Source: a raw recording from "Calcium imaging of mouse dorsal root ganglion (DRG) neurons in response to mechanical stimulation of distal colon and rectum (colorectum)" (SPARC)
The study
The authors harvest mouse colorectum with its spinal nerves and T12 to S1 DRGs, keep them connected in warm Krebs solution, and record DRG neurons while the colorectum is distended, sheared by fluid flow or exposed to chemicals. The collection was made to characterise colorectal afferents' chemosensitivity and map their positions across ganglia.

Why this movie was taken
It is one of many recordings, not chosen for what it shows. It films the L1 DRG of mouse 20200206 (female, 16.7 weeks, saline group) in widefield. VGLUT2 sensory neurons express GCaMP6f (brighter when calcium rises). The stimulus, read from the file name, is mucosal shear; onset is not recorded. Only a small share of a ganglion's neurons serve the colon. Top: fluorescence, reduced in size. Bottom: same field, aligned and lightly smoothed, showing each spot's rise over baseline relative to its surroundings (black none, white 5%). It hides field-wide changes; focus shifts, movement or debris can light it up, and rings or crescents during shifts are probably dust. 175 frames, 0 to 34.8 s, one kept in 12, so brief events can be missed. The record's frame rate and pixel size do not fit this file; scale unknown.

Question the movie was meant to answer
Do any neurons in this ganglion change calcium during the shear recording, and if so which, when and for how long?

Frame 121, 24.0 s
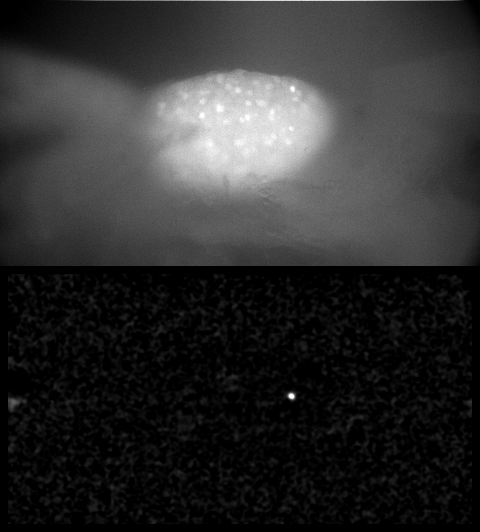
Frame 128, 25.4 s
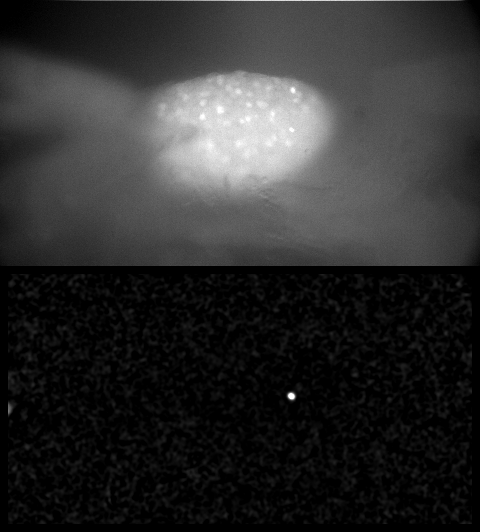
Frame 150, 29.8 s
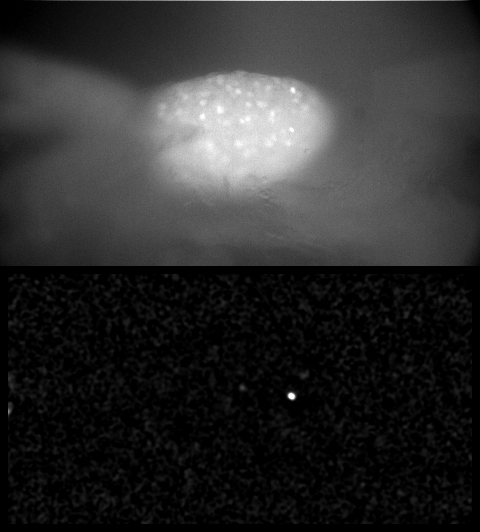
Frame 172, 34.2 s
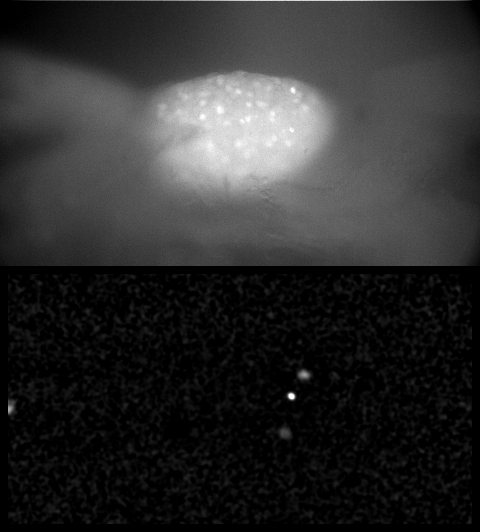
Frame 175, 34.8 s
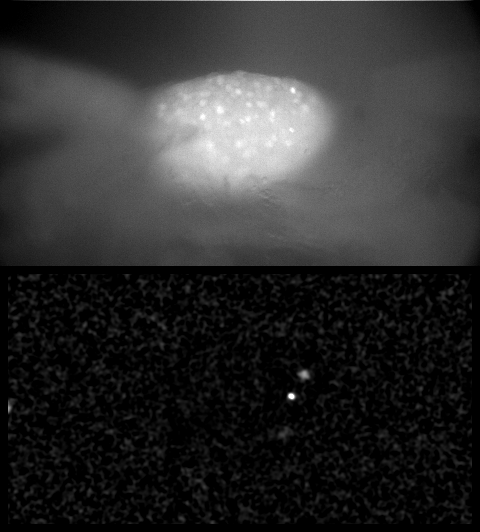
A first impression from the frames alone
A neuron invisible at rest climbs in stages to a high calcium plateau and does not recover. The frames show no signal at this soma through 21.0 s, a faint point at 21.8 s, a small spot at 22.8 s and a saturated map spot from 23.8 s to the end, with the soma now distinct in raw fluorescence. The notes put the steps at about 3%, 10% and 14%, then a slow fall to about 12.5%. Extrusion should normally lower calcium within seconds of a single burst, so continuing spikes are likely. A plateau from calcium store release, slow mitochondrial release or injury discharge would look the same. According to the notes, the cell is silent in three other recordings of this ganglion, including one shear run at another depth. Brief bursts are the usual response of mucosal afferents to stroking, so a plateau of over 10 s would be unusual unless flow continued. Clipping and widefield haze mean the true rise is probably larger.

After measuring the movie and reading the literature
One silent sensory neuron lights up and stays lit
In one recording of a mouse sensory ganglion attached to the colon, one nerve cell that was invisible at rest brightened over about four seconds and was still bright, though slowly fading, when filming ended 14 seconds after it began, but nothing in the file shows that fluid flow in the colon caused it.

The cause cannot be tested in this file: flow onset is not logged, and there is no nerve block, colonic label or repeat at the same focus. One further test came out against the first reader: staging is not confirmed in pixels that never clip.

What is seen is one event in one L1 neuron. For 21 s the cell cannot be told from its surroundings. It then brightens over about four seconds and remains bright, fading slowly, until the file ends 13.6 s after onset. The rise is in unaligned raw pixels, so the processed map did not make it. The spot follows the tissue when it jerks, and before the event its trace does not follow displacement. Keeping one frame in 12 cannot create a change lasting many frames, but it can hide spikes. Clipping at 255 cannot create the rise, but it flattens the top: unclipped pixels fall by 26% by the end, the disc by 15%.

Three stages fit better than one in the aligned disc and in raw tracked pixels, but not in the 18 never-clipped pixels, which are relatively noisier. I treat staging as likely, not shown. No convincing spikes ride on the plateau.

In these somata GCaMP6f normally settles in 1-2 s, so one ordinary burst does not explain the elevation. Continued fast firing or slow calcium removal would. Large spike trains can produce plateaus in other DRG neurons. The file cannot choose.

The link to flow is weak. The cell is silent in 3 of 3 other recordings of this ganglion, including the one other shear run. Blurred by up to 3 px the event would still have been obvious there, although that run shows almost no tissue movement and may have had weaker flow. If jerks mark flow, which is inference, the rise starts 15 s late and lasts about 10 s beyond their main period; the largest step is not at a jerk. Two other sites here also rise late. Long elevations are not unique: 4 of 7 sites in a T12 shear movie exceed 8 s, but 0 of 5 and 0 of 2 in the other two shear movies, and some such sites may be drift.

The nearest paper opened is PMC6513768, same lab and preparation, reporting brief summating transients. What remains new is one lasting elevation in an L1 neuron, of unproven cause. Spontaneous or injury activity is at least as likely as shear. The interest is modest: "present during a shear recording" is not "caused by shear".

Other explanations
Probabilities are for cause (first three) and separately for mechanism; cause and mechanism overlap.

Cause 1: spontaneous, injury or preparation-related activity, about 45%. For: dissected tissue (established); two other sites rise late in this movie (x=304,y=108 from about 28 s; x=285,y=165 from about 26.5 s), and the first also rises in the lyr2 distension movie. Against: silent in 3 of 3 other recordings.

Cause 2: prolonged response to shear, about 30%. Evidence above. The silent lyr2 shear run is a weak negative: cells seen in both planes need only 0.75-2 px blur (7 of 7), and the event would still measure 14 levels at 2 px and 9 at 3 px against at most 1 seen. But this cell's own depth is unknown, and that run shows 0.1 px motion against about 2 px, so its flow may have been weaker.

Cause 3: other or unknown, about 22%.

Mechanism rival: non-spike calcium (store or mitochondrial release, early overload), about 40%. For: smooth plateau, 31-36 s decay, single smooth rise adequate in never-clipped pixels. Against: the disc traces favour three stages; decline shows clearance is working.

Artefact (motion, focus, debris), about 3%. Against: checks.

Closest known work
NEAREST: PMC6513768 (opened in part): same lab, GCaMP6f, ex vivo colorectum-DRG, shear and distension. Same: colorectal somata; summation into a raised baseline at higher firing rates. Differs: return in 1-2 s; the parts read describe no elevation lasting over 10 s; lumbosacral, not L1. Left as new: one lasting elevation in one L1 neuron of unproven origin.

PMC6709205 (opened, passages): ex vivo L5 DRG, GCaMP6s, parvalbumin neurons. Same: trains of more than 50 action potentials gave a decay plateau or a changed rise slope. Differs: electrically evoked, other cell class, slower indicator.

PMC7991386 (opened): source methods; differs as above.

PMC11017743 (opened, passages only): spontaneous activity in L4 DRG in vivo, with true baseline revealed by nerve lidocaine. Differs: inflammatory pain models, GCaMP6s.

PMC12140901 (abstract only): adjacent neurons fire together after nerve injury, triggered by vessel motion. Differs: saline-group mouse, and sites here rise at different times.

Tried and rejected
- Three stages in never-clipped pixels: came out against (BIC 11.4 for three, 3.9 for one). A skewed single rise (Richards) did not beat a plain one in any of the 3 measures, nor did two sigmoids.
- Interpolation making the steps: rejected, raw tracked pixels show them. Clipping shaping them: not excluded.
- lyr1 and lyr2 shear as one two-camera recording: rejected (shift r=-0.01, background r=-0.04).
- Steps paced by jerks: rejected for the largest of three.
- Lyr2 silence from defocus alone: unlikely up to 3 px blur, own depth unknown.
- Spikes on the plateau: not established.
- Unique duration: rejected, other sites last over 8 s.
- Brief events between kept frames (one in 12): cannot be tested here.
- Searches found no lasting rise to colonic shear.

